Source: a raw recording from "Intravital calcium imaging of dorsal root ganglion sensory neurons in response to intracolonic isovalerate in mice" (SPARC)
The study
The authors image L6 dorsal root ganglia, exposed by laminectomy, in live isoflurane-anaesthetised NaV1.8-GCaMP6s mice of both sexes. They test whether isovalerate (200 µM), given into the colon through a rectal catheter, affects sensory neuron activity, and whether serotonin signalling is involved, using the 5-HT3 receptor antagonist alosetron given 10 min beforehand in a separate group.

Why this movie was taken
It is one of many recordings made at baseline and after enema, and was not selected for what it shows. This mouse is in the isovalerate group without alosetron. Which protocol step this file covers, and when or whether the enema is given during it, is not recorded. Grey is GCaMP6s in NaV1.8 neurons (brighter when calcium rises), a single confocal view, lightly smoothed, gamma 0.7, one fixed contrast for the whole movie. There are 369 frames over about 374 s (about 1 frame per second), at 1.66 µm per pixel. Movement is not corrected, so shifts of the tissue or focus can change apparent brightness. No clock, scale bar or labels are printed.

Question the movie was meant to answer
Does calcium in individual neurons of the ganglion change during the recording, and if so, in which cells, when and for how long?

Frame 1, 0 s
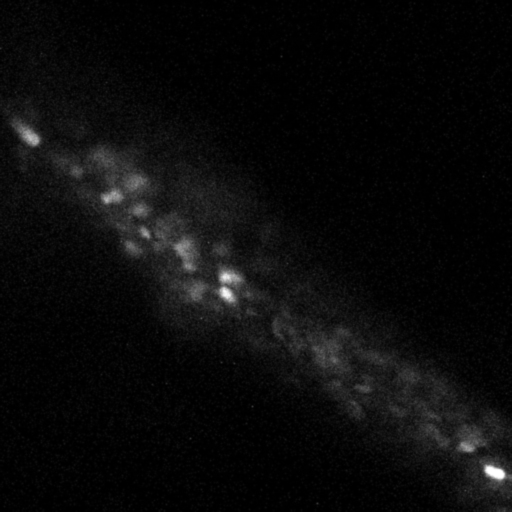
This is a living L6 dorsal root ganglion, whose sensory neurons each send one axon branch to peripheral tissue and another to the spinal cord. NaV1.8 marks mainly nociceptors and other slow-conducting afferents. When a peripheral ending fires, the spike can invade the soma and open voltage-gated calcium channels, so GCaMP6s brightens there and fades over seconds as calcium is cleared. L6 carries colonic afferents in the pelvic nerve, but known tracing work shows that these are a minority among neurons serving skin, muscle and other pelvic organs. The experiment asks whether isovalerate in the colon excites them, possibly through enterochromaffin cells that release serotonin onto 5-HT3 receptors on their endings.

At the start, most visible neurons probably sit near resting calcium: clustered somata glow weakly, and some toward the lower end of the ganglion show only faint outlines. A few stand out, including a neighbouring pair mid-ganglion and one compact, probable soma near each end. These could be firing, hold high resting calcium, express more GCaMP6s, or simply lie in better focus; damage from the laminectomy could also load a cell with calcium. One frame cannot separate these. A rise and decay confined to one cell would indicate activity, whereas neighbours changing together would suggest tissue movement.

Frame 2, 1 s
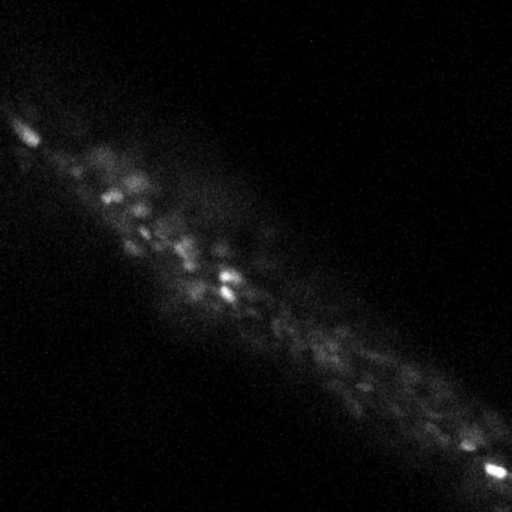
Most neurons show no clear calcium change over this second, but one small, dim cell may be recovering from a transient. It lies in the lower ganglion, just upstream of an elongated profile, and loses about a third of its GCaMP6s signal. GCaMP6s falls over a second or more after firing, so this could be the tail of a burst that ended before the recording began. One step in one faint cell is weak evidence. The bright pair mid-ganglion and the lower end cell keep their signal, which does not yet separate high resting calcium or strong expression from firing.

The whole ganglion also moves by about 2 µm, so faint outlines sharpen or blur together and the upper end cell dims. Calcium entry in one neuron would not displace its neighbours; breathing or the arterial pulse probably moves the tissue. Small changes shared by neighbours should therefore not be counted as activity.

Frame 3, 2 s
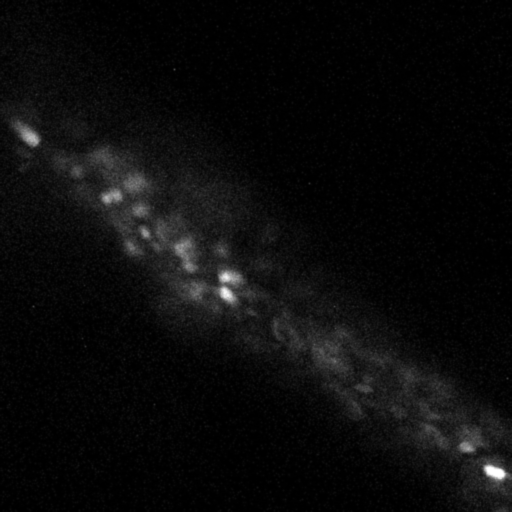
The small dim cell upstream of the elongated profile stays faint, although the ganglion has moved most of the way back to its starting position. Motion alone should have restored its signal, so it was more probably clearing calcium after a small transient. No other neuron begins a distinguishable response in this second.

The bright pair mid-ganglion and the lower end cell hold their GCaMP6s signal for a third frame, which makes the falling phase of a brief transient a little less likely in them. Steady firing, raised resting calcium or strong expression all remain possible, and the lower end cell is displayed so near maximum that a modest change there could be hidden. The upper end cell has regained the signal it lost a second ago, as expected if the tissue merely slid through the optical section and back.

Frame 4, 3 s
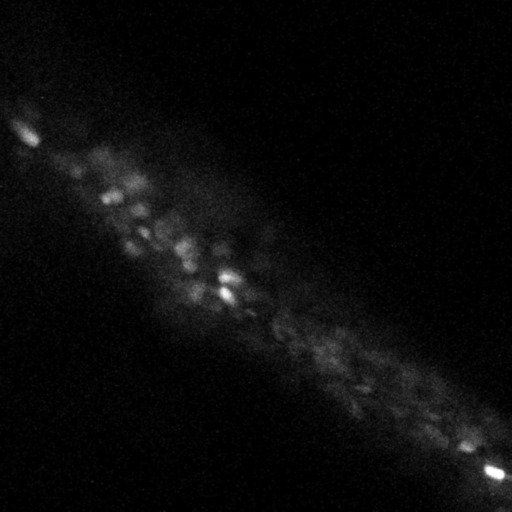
No neuron shows a calcium rise that stands apart from its neighbours in this second. The bright mid-ganglion pair and the end cells keep their GCaMP6s signal, so nothing new separates sustained calcium from strong expression in them.

In the upper ganglion, a large, dim soma just upstream of the mid-ganglion cluster becomes better defined, while the gap within the bright doublet farther up blurs and the small cell between them dims slightly. Calcium entry could brighten the large soma, but these mixed, simultaneous changes in neighbours fit a slight shift of the optical section better. The large soma would need to keep brightening, then decay while its neighbours stay steady, to count as an active neuron.

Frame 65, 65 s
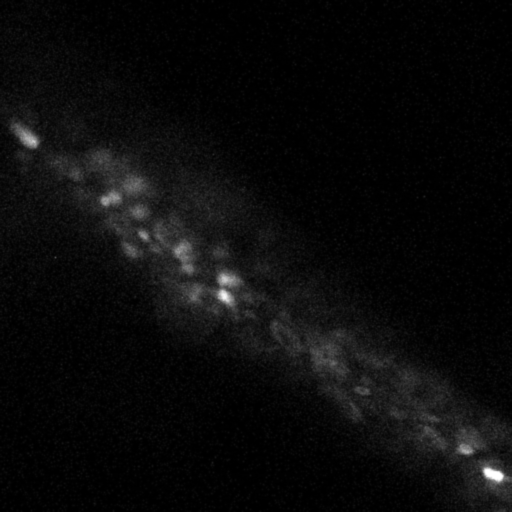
At least one neuron fires repeatedly during this first minute. In the gap between the two bright mid-ganglion somata, a soma about 20 µm across nearly doubles its GCaMP6s signal at about 20, 39 and 58 s. Each time it rises within two to three seconds and is half gone a few seconds later. The rise is confined to the gap and comes without an extra shift of the tissue, so it is probably a third, normally dim neuron squeezed between the pair. Small cells in the lower ganglion also flash: one just upstream of the elongated profile several times between 28 and 58 s, and one touching that profile at 35 s.

The bright cells behave differently. The end cells hold their level, which suits strong expression or raised resting calcium, whereas the upper pair member loses about a fifth of its signal. The lower member dips for some 20 s around 30 s and recovers, through slow calcium change or a shift of focus. Some lower profiles look like rims around darker centres, probably somata cut through nuclei, from which GCaMP6s is usually excluded. Whether any of this firing follows isovalerate cannot be told.

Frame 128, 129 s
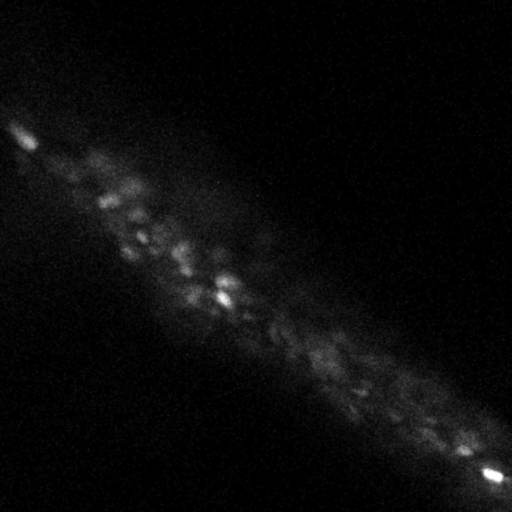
Several neurons in the lower ganglion fire in a loose burst between about 74 and 95 s. The small elongated cell is strongest: its GCaMP6s signal jumps about fourfold at 79 s, falls by half in 3–4 s, and jumps again at 88 s before it has recovered. A cell just below the lower end cell, almost invisible at rest, rises about fourfold at 81 s. A few others flash within seconds, including dim cells near the ganglion's edge and one in the upper ganglion, while a faint cell brightens more slowly between about 90 and 115 s. Abrupt rise and graded decay, in separate cells at different seconds, is the signature of spikes invading somata; motion would alter neighbours together.

The neuron between the mid-ganglion pair continues its own rhythm, at about 78, 99 and 122 s. A shared peripheral event, such as body movement or a pelvic organ contracting, could have recruited the burst, but nothing here reports the stimulus. By 129 s these cells are near rest again. The upper doublet has dimmed and merged and the large soma beside it is fainter, probably through slow focal drift.

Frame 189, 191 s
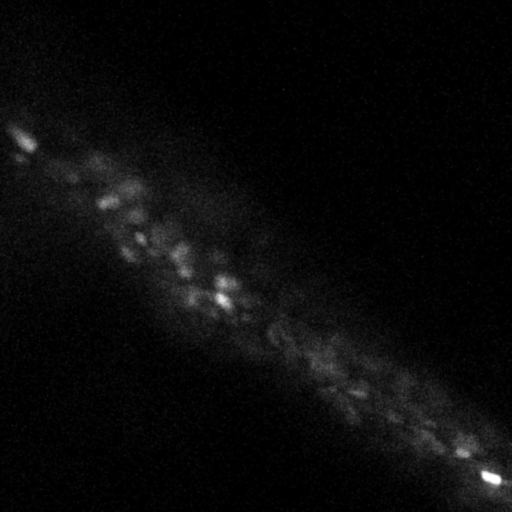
The ganglion is quieter in this minute, with a few neurons still firing. The cell between the mid-ganglion pair brightens at about 145, 162 and 177 s, so its transients now span more than two and a half minutes at intervals of roughly 15–25 s. Such regularity suggests a rhythmic drive at its ending or a pacemaking tendency of its own membrane.

In the lower ganglion, the elongated profile looks broader and brighter near the end because a small neuron touching it fires at about 162, 182 and again near 190 s, roughly doubling its GCaMP6s signal. The elongated cell itself, which rose fourfold in the earlier burst, changes little. A second small cell just upstream also flashes near 165, 182 and 190 s, so the two may share input.

The mid-ganglion pair and end cells keep their rank, favouring strong expression or raised resting calcium. There is no burst across many cells like the one at 79–90 s, whether or not isovalerate has been given.

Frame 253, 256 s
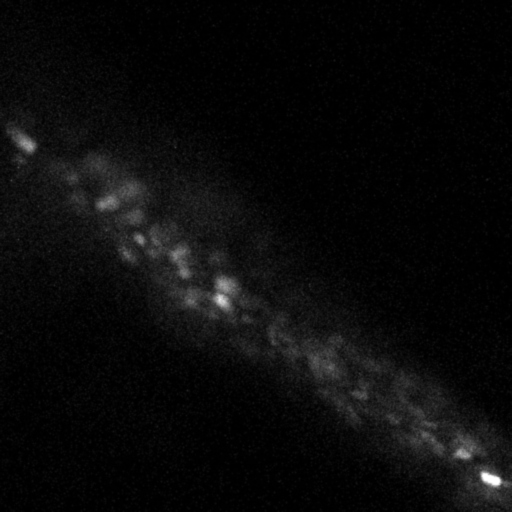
A second, tighter burst recruits at least seven cells between about 196 and 202 s, the clearest group activity so far. Two cells flanking the lower end cell rise first, three- to fourfold at 197–198 s. A broad, blurred profile and two other dim lower cells follow, then a dim upper-ganglion cell at 200 s and one in the cluster below the mid-ganglion pair at 201 s. Most fall by half within 2–3 s; the blurred profile takes tens of seconds, perhaps through prolonged firing. The onsets are staggered and the tissue moves no more than usual, so calcium entry is the best explanation.

Several of these cells, including the one below the lower end cell and the upper-ganglion cell, also fired in the burst at 79–90 s. The elongated cell adds a small transient at 207 s. A common peripheral input or coupling within the ganglion could recruit them together; the enema is one possible trigger, but its time is unknown. Sparser firing follows at about 240 and 249 s.

The cell between the mid-ganglion pair fires at about 205 and 225 s, then for longer at 248–256 s. That last episode, not a rise in the upper member itself, makes the upper soma look fuller at 256 s.

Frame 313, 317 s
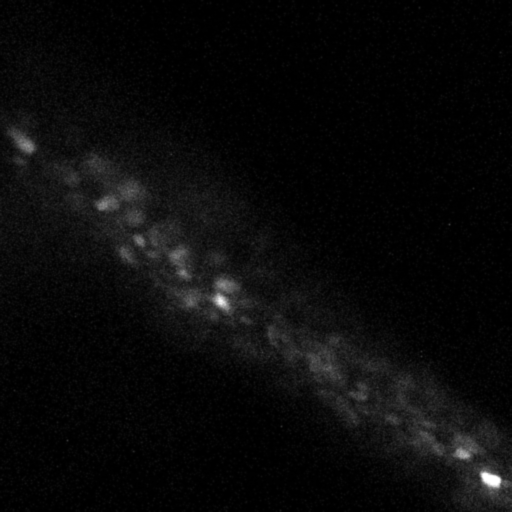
Firing returns to scattered single neurons in this minute. Three small lower-ganglion cells flash one after another at about 269, 271 and 274 s, the neuron touching the elongated profile fires at 280 s, and three more lower cells, one beside the lower end cell, rise at about 306–308 s. Most of these rises are modest, about twofold, and over within seconds, so they involve fewer cells than the burst at 196–202 s. The late trio may still reflect shared input.

The neuron between the mid-ganglion pair fires at about 282 and 298 s and is at rest by 317 s. The upper member therefore looks flatter again, because the neighbour that had filled out its edge is silent. Its partner is only slightly brighter than a minute ago after a slow rise and partial fall peaking near 290 s, which could be calcium or focus.

The lower end cell still reads near maximum, so activity there could be masked. The upper end cell is dimming, as the upper doublet and large soma did earlier, probably through slow drift of the section.

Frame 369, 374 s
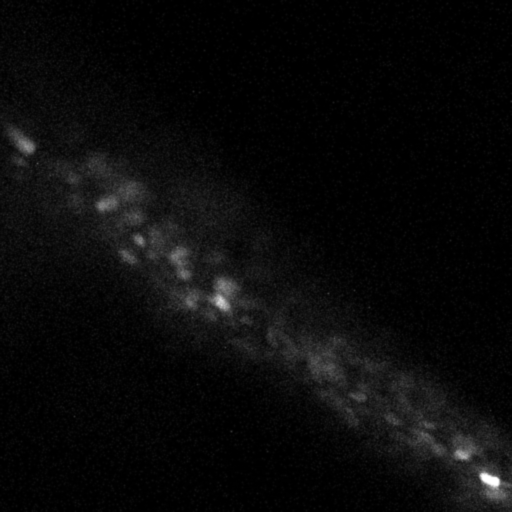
A neuron beside the lower end cell becomes active as the recording ends. Its GCaMP6s signal is steady until about 365 s, then rises about two and a half times within a few seconds and is still high at 374 s, so its recovery is not seen. The bright end cell keeps its outline meanwhile, which argues against re-sectioning. Nearly ten seconds of elevation suggests a run of spikes rather than one.

The neuron between the mid-ganglion pair fires at about 322, 346 and 371 s. The last transient explains why the upper member looks full again. Scattered small cells also flash, including the one touching the elongated profile at about 361 s.

Sparse, recurrent firing of individual NaV1.8 neurons is therefore present to the end, with two group bursts before it. The brightest somata keep their rank for over six minutes, probably through strong expression or raised resting calcium. Colonic afferents outside this plane could be missed, and without a known enema time none of this can be assigned to isovalerate.

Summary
NaV1.8 sensory neurons carry spikes from their peripheral endings toward the spinal cord. Spikes that invade the soma open calcium channels, so GCaMP6s brightens in single cells and fades over seconds. That happens repeatedly here. About two dozen small, mostly dim cells, chiefly in the lower ganglion, show abrupt rises of roughly 1.5- to 4-fold; in the clearest, the signal halves in 2–4 s. One neuron, lodged in the gap between the two bright mid-ganglion somata, fires about every 22 s throughout. Two loose bursts, near 74–95 s and 196–207 s, recruit several cells each.

The brightest somata are not the active ones. The mid-ganglion pair and the end cells keep their rank from 0 to 374 s, probably through strong expression or raised resting calcium. The ganglion drifts about 15 µm, mostly before 220 s, and many upper-ganglion somata dim.

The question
Yes, calcium changes in individual neurons. The gap neuron peaks near 20, 39, 58, 78, 99, 122, 145, 162, 177, 205, 225, 253, 282, 298, 322, 346 and 371 s, usually with a half-width of 3–6 s. The elongated lower cell rises about fourfold at 79 and 88 s, and weakly at 207 s. A cell below the lower end cell fires at 81, 198, 206 and 249 s; one above it at 197 s; one in the cluster below the pair at 201 and 240 s; and one beside the end cell from about 366 s until the recording stops. Single-cell confinement, abrupt onset and graded decay argue against motion, which is shared and usually about 1 µm from frame to frame. Most other visible somata show no clear transient. Without an enema time, spontaneous firing cannot be separated from a response to isovalerate.

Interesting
First, the gap neuron is fairly regular, with intervals of 14–28 s. It could follow a rhythmic peripheral drive, such as gut or bladder contraction, or generate its own rhythm. In an inflamed-paw model, lidocaine on the nerve abolished most spontaneous DRG transients, so most arose peripherally (PMC11017743). Confidence that it is calcium activity is high; confidence in the cause is low. Lidocaine on the nerve, with colonic and bladder pressure recordings, would separate the options.

Second, the bursts include some of the same cells, among them the elongated cell, the cell below the lower end cell and one in the upper ganglion. More cells fire together than expected if their timing were independent. Shared peripheral input is my first guess. Clustered firing of adjacent neurons, triggered by movement of small vessels, is known in nerve-injured ganglia (PMC12140901), but no injury is recorded here and the cells are mostly scattered. The enema could be a trigger. Colorectal neurons are under a tenth of L6 neurons (PMC6513768), so tracer labelling from the colon and a logged enema time are needed.

Third, the upper pair member loses over half its signal and the upper end cell about a third, while the soma next to the lower end cell brightens slightly. Uniform bleaching would not do this, so drift or tilt of the section is likely, though falling resting calcium could contribute. The lower end cell stays saturated and could hide activity. A calcium-insensitive red marker, a z-stack and lower detector gain would help.

